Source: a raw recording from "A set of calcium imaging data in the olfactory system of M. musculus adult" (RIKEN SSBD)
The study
In vivo two-photon GCaMP imaging of the adult mouse olfactory system, from sensory neurons to mitral/tufted cells, comparing activity during nasal airflow and during odors at several dilutions.

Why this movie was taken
It is one trial of a concentration series with amyl acetate, ethyl hexanoate and no-odor blanks. The mouse is alive and tracheotomized, with artificial sniffing (one cycle per 0.6 s, inferred). GCaMP3 reports calcium in olfactory bulb mitral/tufted cells (probably dendrites in glomeruli, inferred). The odor is amyl acetate 1:2700, read from the file label. Stimulus times were not recorded; onset near 55 s is inferred from sampled trials of the series. Both panels show the same 509 x 24 µm strip, 0.66 µm per pixel. Top: fluorescence in gray, fixed contrast, lightly smoothed. Bottom: blurred dF/F against the 48-53 s mean; black no change, red +30%, yellow +80%, white +150% or more, blue -25%, cyan -50%. There are 207 frames, 0.106 s apart, each the mean of 3 scans, covering 48.0-69.8 s of a 73 s recording. Motion, bleaching and detector offset are not corrected.

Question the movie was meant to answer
Does mitral/tufted calcium change during the trial with this odor dilution, and if so where, when, in which direction, and with what relation to the sniff cycle?

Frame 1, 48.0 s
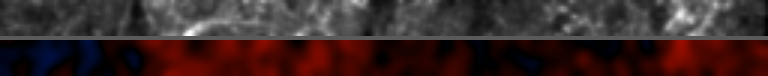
Mitral and tufted cells are the output neurons of the olfactory bulb. Each typically sends one apical dendrite into a single glomerulus, where it branches into a tuft and receives glutamate from sensory axons that share one odorant receptor. Periglomerular and granule cells inhibit them, so an odor can raise or lower their firing. GCaMP3 reports the calcium that enters with depolarization and spikes, though more slowly than the spikes themselves. Here the labelled processes form a fine mesh, with darker gaps between brighter patches that are probably separate glomeruli; the bright curved process may be a dendrite, but a strip 24 µm wide cannot settle this.

Artificial sniffing draws air through the nose about every 0.6 s, and known work shows that airflow alone can drive sensory neurons, which respond to mechanical as well as chemical stimuli. The test is whether dilute amyl acetate, expected near 55 s, changes this ongoing activity.

Before odor, the tissue is already uneven: calcium is modestly above its own baseline mean in a broad bright patch and in another near the far end, while the opposite end is slightly below. Because this frame lies within the baseline window, these are probably ongoing, perhaps sniff-linked, fluctuations; one frame cannot separate them from noise or motion.

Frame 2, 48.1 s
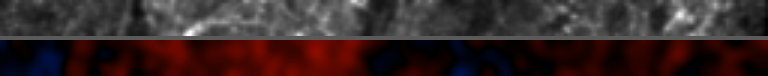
The mitral and tufted cells still show only low-level baseline fluctuation, well before the expected odor. In the broad bright patch, calcium stays about 10% above its own mean in both frames, and the elevation stops near the dark gap at the patch's edge. That persistence makes pure noise less likely there. It would fit dendritic tufts of one glomerulus sharing a common sensory input, though a focus shift could also change a whole patch together.

The cells of the patch near the far end behave differently: their signal falls from about 10% above the mean to about 4% within 0.1 s. A fall this small and fast is within reach of the indicator, since GCaMP3 lost half its signal in about 0.2 s after spike trains in cortical slices (PMC3465963). It could therefore be calcium clearing after a sniff that this patch met slightly earlier than the broad one, or simply noise. The interval covers only about a sixth of a sniff cycle, too little to test for a rhythm.

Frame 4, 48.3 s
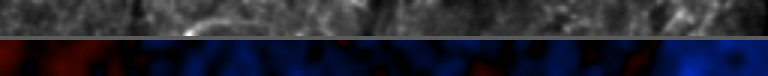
The mitral and tufted cells are still before odor, and signal now falls across most of the strip. The broad patch goes from about 10% above its own mean, through a weaker intermediate, to about 4% below in about 0.2 s. The far-end patch falls furthest, to about 10% below, while the opposite end rises to about 4% above, so this is not a uniform loss of brightness. The far-end signal has dropped over successive frames, which argues against noise.

The decline crosses the dark gap, so the process is not confined to one presumed glomerulus. Many glomeruli losing airflow-driven input between sniffs could do this, each from its own starting time, and the fall is not too fast for GCaMP3. The far-end processes dim together and keep their layout, so a lateral shift of the tissue explains little; a small focus change remains possible. A sniff-linked rhythm would have to recur about every 0.6 s.

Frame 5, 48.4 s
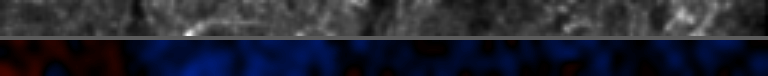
The mitral and tufted cells remain in their pre-odor baseline, but two regions now part ways. Signal in the broad patch keeps sinking, to about 6% below its own mean, completing a slide of roughly 16 percentage points over about 0.3 s. The deepest dip stays largely between the dark gaps flanking the patch, while the neighbouring end stays slightly raised. That suits tufts sharing one glomerular input and losing calcium together, probably as airflow drive wanes between sniffs, though a local focus change is not excluded.

The far-end cells instead begin to recover, from about 10% to about 3% below their mean in one frame, after a fall that had taken three. They fell first and now turn first, so this patch seems to run ahead of the broad one by up to a frame, as expected if sensory axons of different receptor types, or cells under different local inhibition, follow the airflow with different delays. Its fine processes keep the same form as they brighten. A sniff-linked reading predicts that the broad patch will recover soon and repeat.

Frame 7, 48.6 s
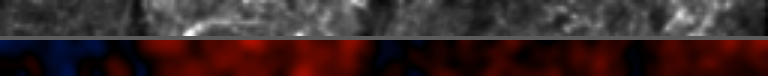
The mitral and tufted cells of the broad patch now recover, as a sniff-linked reading predicted: their signal climbs in two steps from about 6% below its mean to about 10% above within about 0.2 s. The rise fits calcium entering together in tufts of one glomerulus as airflow drives its sensory axons. It ends at both flanking dark gaps, while the neighbouring end falls from slightly raised to slightly below baseline.

That opposition was also present at 48.0 s, about one sniff cycle ago, so the pattern seems to have returned on time. Opposite changes could mean different sniff phases or local inhibition, but they are small and one repeat is not a rhythm. Fine processes in the patch stay in place, within about 0.1 µm, as it brightens, so sideways movement with breathing or heartbeat does not explain the change; movement in depth is harder to exclude. The far end rises first, reaching about 8% above its mean a frame before the broad patch peaks. This is pre-odor activity, not an amyl acetate response.

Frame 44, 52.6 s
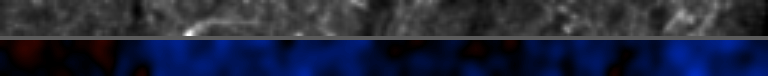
The mitral and tufted cells are still in their pre-odor state and have kept an airflow-linked rhythm of about 0.6 s for four seconds, but the broad patch has just missed a beat. Through most of the interval its signal swings about 8% either side of its mean once per sniff. At about 51.6 s it hardly recovers and then sinks to about 17% below the mean at 51.9 s, while the far-end cells still rise on time, though a little less. By 52.2 s the broad patch is back to about 5% above, and it then falls to 9% below in the next normal trough. The loss fills the patch between its dark gaps, so it looks like one glomerulus briefly losing drive or being inhibited. The tissue slipped sideways by about 0.4 µm near 51.4 s but was back in place at the deepest point; a brief focus change remains possible.

The far end leads the broad patch by up to a frame in each cycle, and the opposite end runs roughly out of phase, so regions differ in sniff timing or inhibition. The far-end swing, from about 8% above to 10% below in 0.3-0.4 s, is within the reach of GCaMP3. Its processes brighten and dim as a set without moving. These swings, and the occasional deeper dip, are what any amyl acetate response must exceed.

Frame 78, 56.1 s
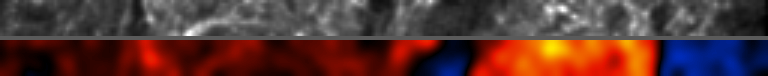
Mitral and tufted cells in a previously quiet stretch beside the far-end patch now respond strongly, probably to amyl acetate. Their calcium signal leaves baseline at about 55.1 s, reaches about 65% above it within 0.2-0.3 s, and averages about 80% at 55.7 s, with the brightest parts above 110%. Late in that sniff it is still about 45% up, far beyond the pre-odor swings. Fine processes there brighten in place, so movement is a poor explanation. The response spans roughly 110 µm and stops sharply at the far-end patch, as expected if one glomerulus, a large one, receives axons carrying a sensitive receptor. Each inhalation probably adds calcium before GCaMP3 has recovered from the last.

A second, smaller group of processes joins about half a second later: a cluster just beyond the broad patch's dark gap rises to about 20-30%, perhaps the edge of a second, more weakly driven glomerulus. The broad patch peaks about a frame after the main response at about 22% and no longer sinks below its mean, so it may be weakly excited too. The far-end cells still reach baseline at 55.2 s, then slide to about 17% below it by 56.0 s. That later start could reflect lateral inhibition, or odor reducing their own sensory drive; this interval cannot separate them.

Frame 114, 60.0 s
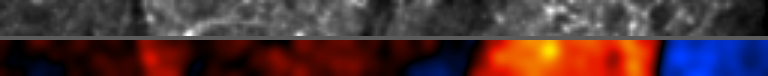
The mitral and tufted cells of the responding glomerulus are still clearly active about 5 s after the inferred odor onset, while those of the far-end patch are held further down. Over one sniff the responding region sinks from about 43% to 26% above its mean, then recovers within roughly 0.2 s as the next inhalation probably delivers odor. This ripple is about three times the region's pre-odor swing, but the region no longer approaches the 80% average of 55.7 s; probably sensory neurons have adapted or inhibition has built up. The small cluster beside the dark gap faded sooner, back near baseline by about 58 s.

The far-end patch now stays about 17-26% below baseline throughout the sniff, with parts below 30%, and its sniff-linked swing has shrunk to about half. Its fine processes dim in proportion and keep their layout, and the change stops at the same border, so bleaching, tissue shift or focus drift explains it poorly. Ongoing calcium activity has therefore probably been reduced, by lateral inhibition or by weaker sensory input. The surviving swing, with its low point at the same time as the neighbour's within a frame, suggests that some airflow drive remains.

The broad patch is back near its mean, and the zone around the curved process dips slightly below it, so its possible weak excitation has largely faded.

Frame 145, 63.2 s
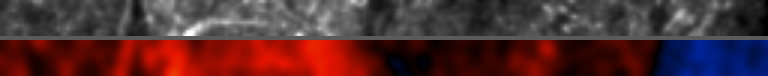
The mitral and tufted cells have probably lost their odor drive by now: the strongly responding glomerulus has fallen from about 26-43% above its mean to about 7-17% across a whole sniff, apart from one small brighter spot. Its loss steepens after 61.3 s, which fits odor ending, though the offset was not recorded.

The far-end cells are no longer held down throughout the sniff. Released in steps between about 61.5 and 62.4 s, they swing from about 13% below their mean to 6% above and back, so their airflow-linked cycle has returned. A release timed so closely to the neighbour's decline argues for a neural cause over steady focus drift. It does not prove that the neighbour was the inhibitor: in a companion trial at 1:100 the far-end cells recovered at about the same time although this glomerulus stayed strongly excited. Inhibition recruited elsewhere by the odor, or odor suppressing their own sensory input, fits both trials.

The broad patch now stays above its mean, from about 15% between sniffs to 40% at the peak, and still peaks about a frame after the far end. Its rise began at about 61.9 s, as the odor response was ending, and is bounded by the same dark gaps. This could be rebound, or odor leaving receptors of a different kind; a focus change is not excluded.

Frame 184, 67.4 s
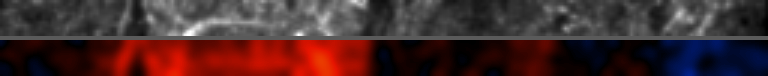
The mitral and tufted cells have largely settled into their airflow-linked rhythm, with no return of the strong odor response. The formerly responding glomerulus stays between its own mean and about 7% above it through a whole sniff. The far-end patch still swings from about 10-12% below its mean to 6% above, so its release has lasted.

The broad patch stays raised but is slowly settling: averaged over a sniff it has come down from about 27% above its mean near 63.5 s to about 20%, and its peaks from about 42% to 30%. Within this sniff it falls to about 8%, climbs to 30% in 0.2-0.3 s, then declines. It still peaks up to a frame after the far end, while the opposite end runs out of phase. So the elevation has outlasted the neighbour's response by about 4 s, long for a brief rebound, though a slow network recovery or lingering odor drive remains possible. The narrow band beside the dark gap is raised too, and it keeps pulsing in step with the patch, as a process belonging to the same glomerulus would. The patch keeps its layout to within about 0.1 µm sideways; a small change in focus cannot be ruled out.

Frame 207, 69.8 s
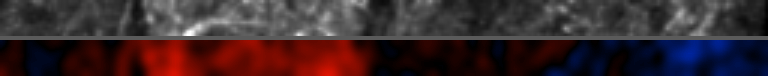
The mitral and tufted cells end the trial in their airflow-linked rhythm, with no sign of renewed odor drive. The glomerulus that responded strongly stays within about 5% of its mean through the sniff, apart from a slightly brighter spot, and the far-end patch still swings from about 11% below its mean to 8% above. The excitation and the far-end suppression were therefore both transient, as expected of an odor response.

The broad patch remains raised, cycling from about 9% to 30% above its mean and peaking up to a frame after the far end, while the opposite end dips. Its level has hardly changed since 67 s, after the slow decline that followed the odor. The fall between peaks takes about as long as the rise, 0.2-0.3 s each, which GCaMP3 can follow when calcium is driven and cleared on every sniff, so tissue movement is not needed to explain the swing. A level that has stopped declining could be a lasting change in this glomerulus's drive or inhibition, or a small focus shift; one trial cannot decide.

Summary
Mitral and tufted cells receive sensory-axon input within glomeruli, while local interneurons inhibit them. Before odor, calcium in the broad patch cycled about 8% either side of its mean every 0.6 s, probably from airflow-driven input, apart from one missed cycle and deeper dip near 51.9 s. At about 55.1 s a quiet stretch, probably one glomerulus, began to respond. Its calcium rose by about 65% within 0.2-0.3 s and averaged about 80% above baseline at 55.7 s. The response then waned in steps, with ripples about 0.6 s apart, as expected if each inhalation renewed the drive while sensory neurons adapted or inhibition built up. A small cluster beside the broad patch was excited more weakly and only until about 58 s. Meanwhile the adjoining far-end patch sank to about 17-26% below baseline and its sniff swing halved. The excited cells lost much of their remaining signal between 61.3 and 62 s and were within about 10% of baseline by 64 s. By 62.4 s the far-end cycle had returned, while the broad patch had risen; it eased from about 27% to 20% above baseline and stayed there through 69.8 s.

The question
Calcium does change, and the movie answers most of the question clearly. One presumed glomerulus, about 110 µm across, is excited from about 55.1 to 62 s, strongest at 55.7 s, while the neighbouring far-end patch is suppressed. A no-odor blank from the same series shows only the sniff rhythm, with no comparable change, and two ethyl hexanoate trials excite the opposite end instead, so the response pattern depends on the odor. Sniff coupling is clear: the responding region's ripple grows from about 3% to 10% either side of its local mean, and the broad patch's lag behind the far end lengthens from about 0.06 to 0.14 s, while in the blank it stays near 0.06 s. Exact sniff phase is unknown because neither odor nor airflow was recorded, and single trials cannot establish dose dependence.

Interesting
First, the far-end cells fall as their neighbour is excited and recover as it declines, across a sharp border. Their processes dim in proportion without changing layout, so I am fairly confident the suppression is neural. Its source is open: at 1:100 the far end recovered while the neighbour stayed excited, so that neighbour is not a sufficient explanation. Odor could reduce the patch's own sensory input; glutamate imaging in other mice found that suppressed mitral/tufted calcium nearly always came with suppressed glutamate input (PMC8059884). Imaging sensory axons and blocking GABA receptors locally would separate these.

Second, the first two or three sniffs give the largest calcium, then the response sags while still rippling. Early sniffs may carry most of the information about this dilution. At 1:100 the same region started lower, held steady and outlasted the odor period, so the sag may depend on concentration. Imaging sensory terminals and mitral/tufted cells in turn would locate the adaptation, with a photoionization detector tracking odor concentration.

Third, the broad patch rises as the odor response ends and stays raised. The blank shows no such rise, sideways movement is only about 0.1 µm, and the start coincides with the apparent odor offset, so a neural after-effect is moderately likely. A focus shift in this trial remains possible; repeats, longer recordings and a stable red marker would test this.

